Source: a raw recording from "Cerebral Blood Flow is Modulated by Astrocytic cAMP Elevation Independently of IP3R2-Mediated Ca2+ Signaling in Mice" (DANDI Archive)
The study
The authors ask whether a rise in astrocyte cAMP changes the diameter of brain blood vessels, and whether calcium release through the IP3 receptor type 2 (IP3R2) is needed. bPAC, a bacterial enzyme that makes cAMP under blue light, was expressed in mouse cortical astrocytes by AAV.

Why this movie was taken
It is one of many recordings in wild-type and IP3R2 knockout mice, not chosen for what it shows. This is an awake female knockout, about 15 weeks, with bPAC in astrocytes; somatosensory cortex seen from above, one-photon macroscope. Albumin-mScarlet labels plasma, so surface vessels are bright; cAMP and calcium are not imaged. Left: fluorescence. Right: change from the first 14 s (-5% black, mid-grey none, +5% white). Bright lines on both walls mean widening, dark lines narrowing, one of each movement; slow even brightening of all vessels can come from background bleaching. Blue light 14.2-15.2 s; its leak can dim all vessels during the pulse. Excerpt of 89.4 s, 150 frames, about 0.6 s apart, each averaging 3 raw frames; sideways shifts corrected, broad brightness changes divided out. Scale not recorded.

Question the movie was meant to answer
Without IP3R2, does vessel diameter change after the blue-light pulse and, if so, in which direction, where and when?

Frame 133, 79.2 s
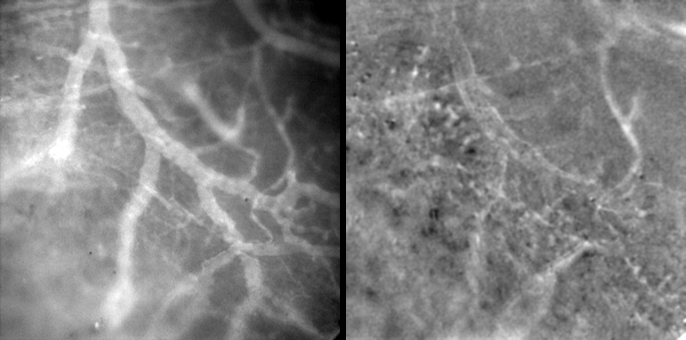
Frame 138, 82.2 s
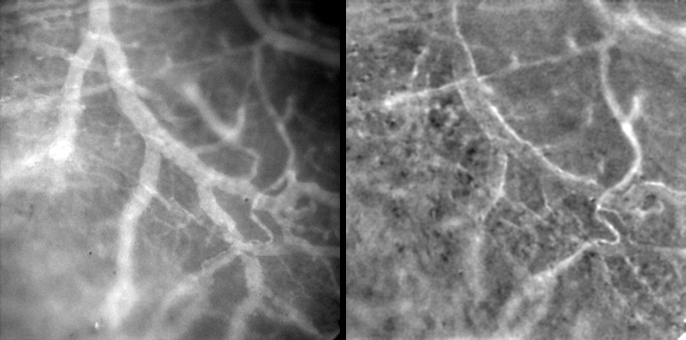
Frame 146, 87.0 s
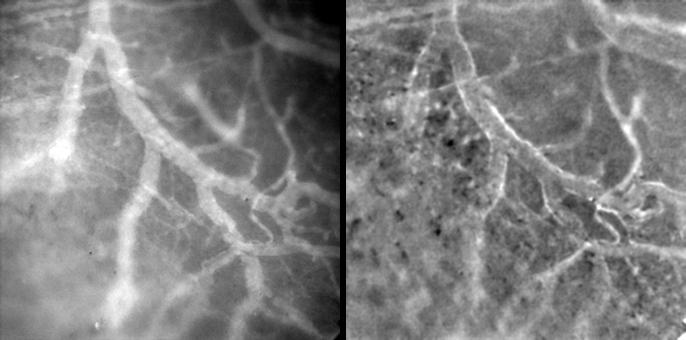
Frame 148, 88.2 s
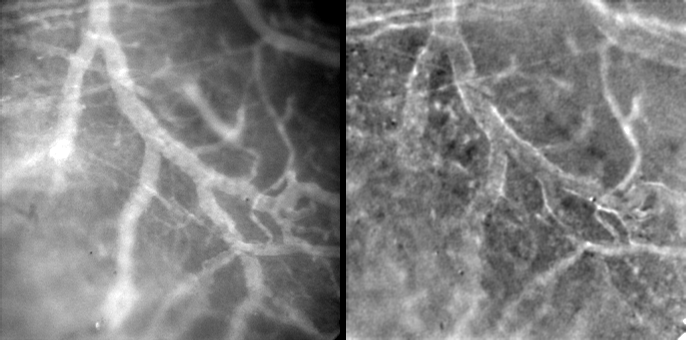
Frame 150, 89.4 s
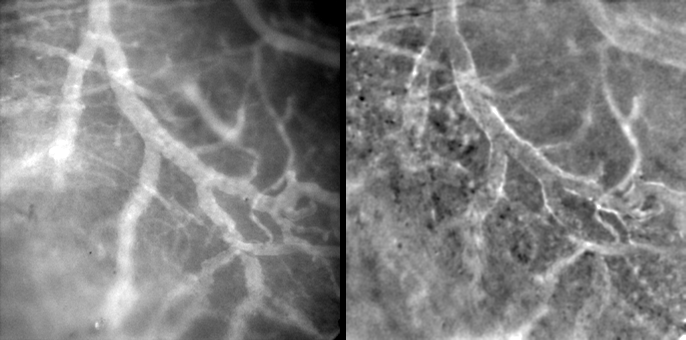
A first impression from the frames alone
Late, network-wide widening in an IP3R2 knockout, first clear about 63 s after the light. Seen in frames: from 78 s the long thin vessel brightens to about 89% above baseline and widens about 11-13%. The trunk (peak about 11%), its descending branch and the far-corner vessel follow, several with lines on both walls, and all are still wide at 89.4 s. Established: bPAC-driven cAMP in neurons decays within tens of seconds, and awake arterioles vary spontaneously. Inference: either slow steps downstream of cAMP that need no IP3R2 calcium release, or arousal, or a large vasomotion swing. It is the largest event here and the excerpt ends before it resolves.

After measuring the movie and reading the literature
Late vessel widening in knockout, probably spontaneous
In one recording of an awake mouse lacking a key astrocyte calcium channel, brain surface vessels widen together about a minute after a light pulse, but vessels in four of four other knockout recordings also widen at irregular times, once before the light, so the pulse need not be the cause.

What cannot be tested comes first. There are no recordings without light or without bPAC, no behaviour traces, and the clip stops before the event ends. The cause is therefore untested.

The widening itself is seen. Between 76 and 84 s, six of six trunk, fork and branch segments step up by 3.8-5.8 points of width, each more than at any earlier time. They reach 3-8% above baseline over 81-86 s. An arteriole-like thin vessel leads by about 2 s, its plasma signal rising from 21% to 79% above baseline. A neighbouring curved vessel stays flat, and simulated contrast or focus changes do not reproduce the step. But the far-corner vessel shows no widening, the upper thin vessel brightens without measured widening, and the crossing vessel cannot be measured. 'Network-wide' is too broad.

Does the light cause it? Four of four other knockout movies contain widenings of about 9-20% in at least one vessel, at irregular times and once before the light. Their timing agrees no better than chance (p = 0.22; with this movie 0.51). One wild-type movie had no responsive vessel and says nothing. The thin vessel also swelled at 40-67 s.

Movement of image areas away from vessels goes with dilation in four of five knockout movies, after removing the pulse (r = 0.49-0.56, p = 0.008). In this movie the link is weaker once the late event is dropped (p = 0.031 or 0.053 by mask). It is absent in the other movie of the same subject id, and depends on the late event in another. Frame difference shows nothing here. Because dilating vessels can push tissue, this suggests arousal and does not show it.

Evidence against an ordinary event: the sustained trunk widening occurs in none of five other movies, and this thin vessel's area signal reaches 89%, against 13-27% elsewhere, with the longest duration (7.8 s versus 1.2-7.2 s). Vessel size and blur differ, so this is not decisive.

The nearest paper opened, PMC10487464, uses almost the same preparation and finds 14.5% light-evoked widening with an opsin and 17.9% without one, attributed to startle, besides spontaneous diameter changes. PMC7556878 reports large spontaneous and locomotion-driven dilations. What remains new is a single uncontrolled example.

My inference is a spontaneous or arousal-linked dilation, with slower, perhaps venous, vessels following (about 0.7). A slow cAMP effect stays possible (about 0.12). The source paper was not found; only its dataset title bears on the question.

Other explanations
1. Slow IP3R2-independent cAMP effect about 64 s after light: about 0.12. For: largest event of this clip, sustained trunk widening seen in no other movie, upward drift after the pulse, dataset title. Against: abrupt 77-82 s onset; timing across movies not above chance; drift not shown to start at the pulse. Needs no-light and no-bPAC trials: not run.
2. Delayed behaviour triggered by seeing light: about 0.06. Four of four other knockout movies dilate at 15.6-16.2 s; here the prompt response is within noise (8.2 versus baseline maximum 8.0). Needs behaviour: not recorded.
3. Vasomotion without behaviour: inside the best explanation; not separable.
4. Bleaching, focus, movement or processing: about 0.07 for the step, higher for the slow drift. Controls in checks argue against; one-sided wall change and the tissue-movement link keep it open.
5. A second light pulse near 77 s: about 0.03. Main contrast dip -0.94 at 14.4 s and -0.63 at 77.4 s, but similar dips at 88.2-88.8 s. Brightness was normalised, so not excluded.

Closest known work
PMC10487464 (opened, passages; nearest): awake mice, Alb-mScarlet plasma, thinned skull, macroscope, blue LED. Arterioles widen 14.5% with Optoα1AR and 17.9% without the opsin, for about 10 s, attributed to seeing the light and startle; arterioles recognised partly by spontaneous diameter changes. Same: preparation, width changes, spontaneous dynamics. Differs: Gq opsin, 3 s light, no knockout, no late trunk event in the passages read. Left as new: only a single uncontrolled example of a sustained trunk widening in a knockout with bPAC.
PMC7556878 (opened, passages): locomotion drives about 20% arterial dilation in awake somatosensory cortex; large spontaneous dilations. Differs: two-photon, neurons manipulated.
PMC12361817 (opened, passages): awake vasomotion in transient bursts, artery to vein delay 0.33 s. Differs: speckle imaging, shorter delay than about 2 s here.
PMC3681769 (abstract only): IP3R2 knockouts keep evoked flow responses. Differs: laser Doppler, evoked.
PMC11931294 (abstract only): locomotion changes artery and vein haemodynamics. Differs: optical imaging spectroscopy, early decrease in large veins.

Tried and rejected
Far-corner, crossing and bottom-left width fits (negative or failing). Dimming, contrast, blur and drift as cause of the step. Frame difference as movement proxy in the main movie (no relation). A shared event near 78 s, suggested by eye after a check (not above chance). A claim that the drift begins at the pulse (baseline slopes too variable). Width fits that jumped in other movies (16130428 'vein', 16130408 'top') not used.

